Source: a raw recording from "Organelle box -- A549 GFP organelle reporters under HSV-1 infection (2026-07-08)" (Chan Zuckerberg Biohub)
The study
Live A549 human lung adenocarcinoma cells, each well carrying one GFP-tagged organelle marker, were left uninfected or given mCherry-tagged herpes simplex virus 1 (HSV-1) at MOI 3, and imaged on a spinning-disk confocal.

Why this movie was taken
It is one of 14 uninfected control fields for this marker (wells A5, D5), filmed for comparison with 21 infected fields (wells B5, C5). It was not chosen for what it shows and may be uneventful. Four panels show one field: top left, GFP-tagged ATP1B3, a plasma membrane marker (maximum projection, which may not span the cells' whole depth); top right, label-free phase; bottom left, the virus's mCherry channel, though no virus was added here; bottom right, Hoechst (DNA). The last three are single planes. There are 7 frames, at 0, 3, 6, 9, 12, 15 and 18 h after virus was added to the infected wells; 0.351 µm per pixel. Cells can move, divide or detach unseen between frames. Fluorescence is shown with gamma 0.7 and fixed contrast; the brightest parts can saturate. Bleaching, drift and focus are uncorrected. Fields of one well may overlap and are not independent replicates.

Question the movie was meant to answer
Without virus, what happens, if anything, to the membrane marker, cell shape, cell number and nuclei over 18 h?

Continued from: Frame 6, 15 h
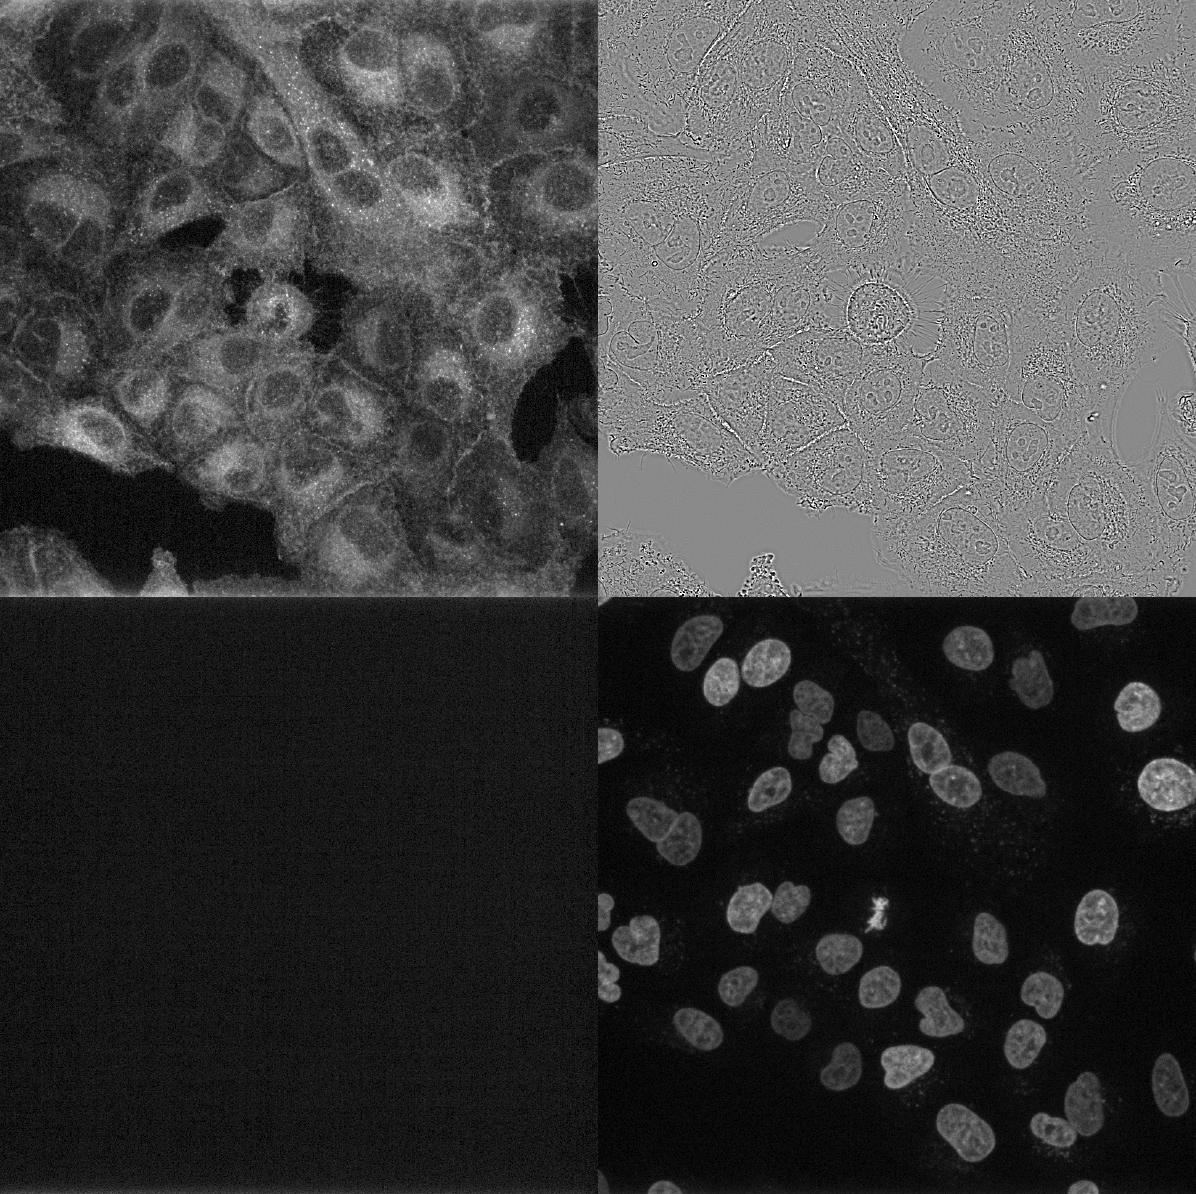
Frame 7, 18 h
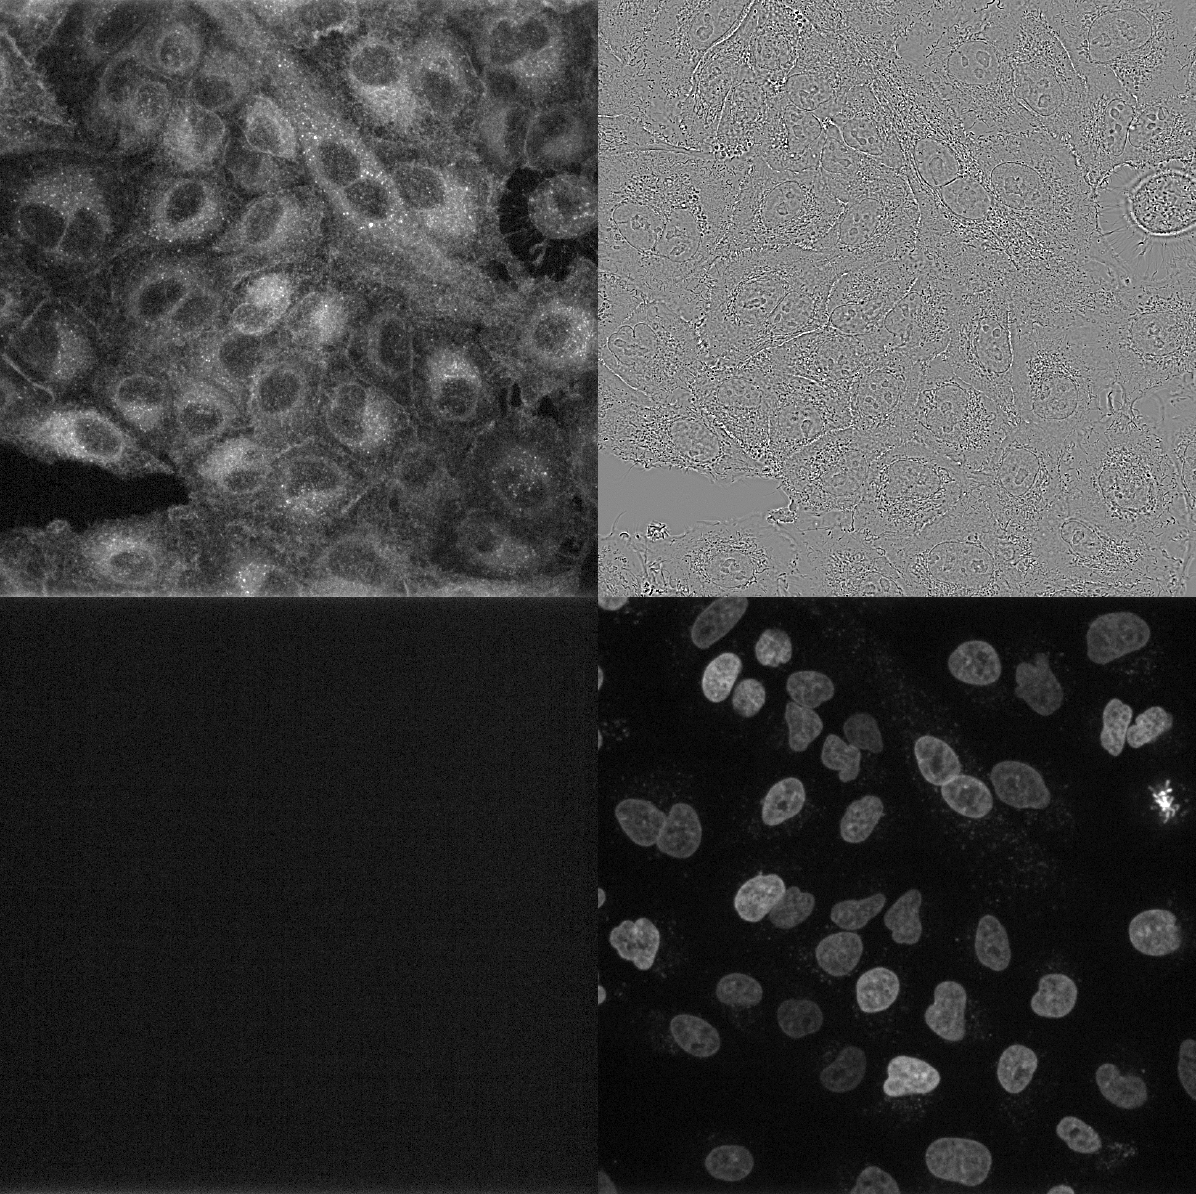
The uninfected layer is still dividing and nearing confluence. The central mitotic cell has finished: two dimmer, irregular interphase nuclei lie about 17 µm apart, and its daughters and neighbours have covered the bare substrate around it. Each daughter has bright ATP1B3 beside its nucleus, probably from a still-thick cell body and regrouped secretory or endosomal membranes. At the right edge, a cell with a large round nucleus has rounded up inside retraction fibres. Its chromosomes form a rosette with splayed arms, consistent with prometaphase. At upper right and upper left, single nuclei have been replaced by smaller pairs, probably two divisions between frames.

The former spindle cell's nucleus advanced about 21 µm more, nearly sealing the right-hand gap, and cells from below narrowed the lower-left one.

Over 18 h, cells have gone from covering about 70% of this field to more than 95%. ATP1B3 per covered area has fallen by about 30% while its summed signal is nearly unchanged, as expected if membrane is spread over more, flatter cells; bleaching could contribute. Puncta and contact lines show no lasting layer-wide redistribution, and mCherry stays empty. Rounding, bright compact cells and lobed nuclei therefore occur here without virus.

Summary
ATP1B3, a β subunit of the Na⁺/K⁺-ATPase, reports the pump-bearing membrane of these cells, which fill bare substrate by dividing and migrating. At 0 h spread islands surround open gaps, with two metaphase plates, an earlier mitotic cell and a rounded cell that is probably also dividing. By 3 h pairs of interphase nuclei replace these cells. Further mitoses follow: metaphase at the left edge at 6 h, telophase at 12 h, a central plate at 15 h and a prometaphase rosette at 18 h. In phase, rounded cells keep retraction fibres, which usually guide respreading (PMC7614879). All the mitotic cells seen before 18 h have daughter nuclei by the next frame. A spindle-shaped cell meanwhile draws its body into its leading process and migrates toward the right-hand gap, ATP1B3 puncta ahead of its nucleus. Cells also enter and leave at the field's edges, and by 18 h only a lower-left gap, the space around the rosette and small openings remain. No mCherry signal appears.

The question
Without virus, the cells proliferate toward confluence. Nuclei rise from about 37 at 0 h to about 51 at 18 h, edge nuclei included. About 14 divisions, inferred from single or condensed nuclei replaced by pairs, account for that gain, so entries and exits roughly cancel. Cell shape changes with rounding, respreading and migration, and many interphase nuclei are lobed throughout. The movie answers these points clearly (0, 6, 15 and 18 h). It answers the membrane question only partly. ATP1B3 per covered area falls by about 30%, mostly by 15 h, while coverage rises from about 70% to 97% and summed signal barely changes. Spreading and dilution among more cells could explain this; bleaching or focus could add to it. Three other control fields also dim, by about 10–30%, whereas two infected fields lose about two-thirds or more, so only the smaller fall belongs to the control. Lopsided perinuclear ATP1B3 is as common at 0 h as at 15–18 h, and puncta and contact lines show no lasting trend relative to their surroundings. Cell loss is uncertain, because detached cells could leave unseen.

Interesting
1. Daughter nuclei are often lobed. One upper-right daughter stays lobed from 3 to 18 h, though less deeply with time, while its sister had largely smoothed by 6 h. Uneven nuclear reassembly or chromosome missegregation could explain this. The lobing is certain, the cause is not. Lamin and H2B reporters imaged every few minutes would test it.

2. The former spindle cell's nucleus travels about 80 µm, nearly straight, from 6 to 18 h (about 7 µm per hour), with puncta ahead of it for much of the way. Stable front–rear polarity is likely; directed delivery of the pump is a guess. Golgi and Rab11 markers, or blocking exocytosis, could separate the two.

3. The large, apparently binucleate cell keeps both nuclei adjacent for 18 h without dividing, while narrowing from a fan to a strip. Failed cytokinesis followed by arrest is possible; a long cycle fits too. p21 staining and FUCCI would help. Hoechst dots around its nuclei could be mitochondrial DNA, lysosomal dye or mycoplasma; TFAM staining, LysoTracker and mycoplasma PCR would distinguish them.

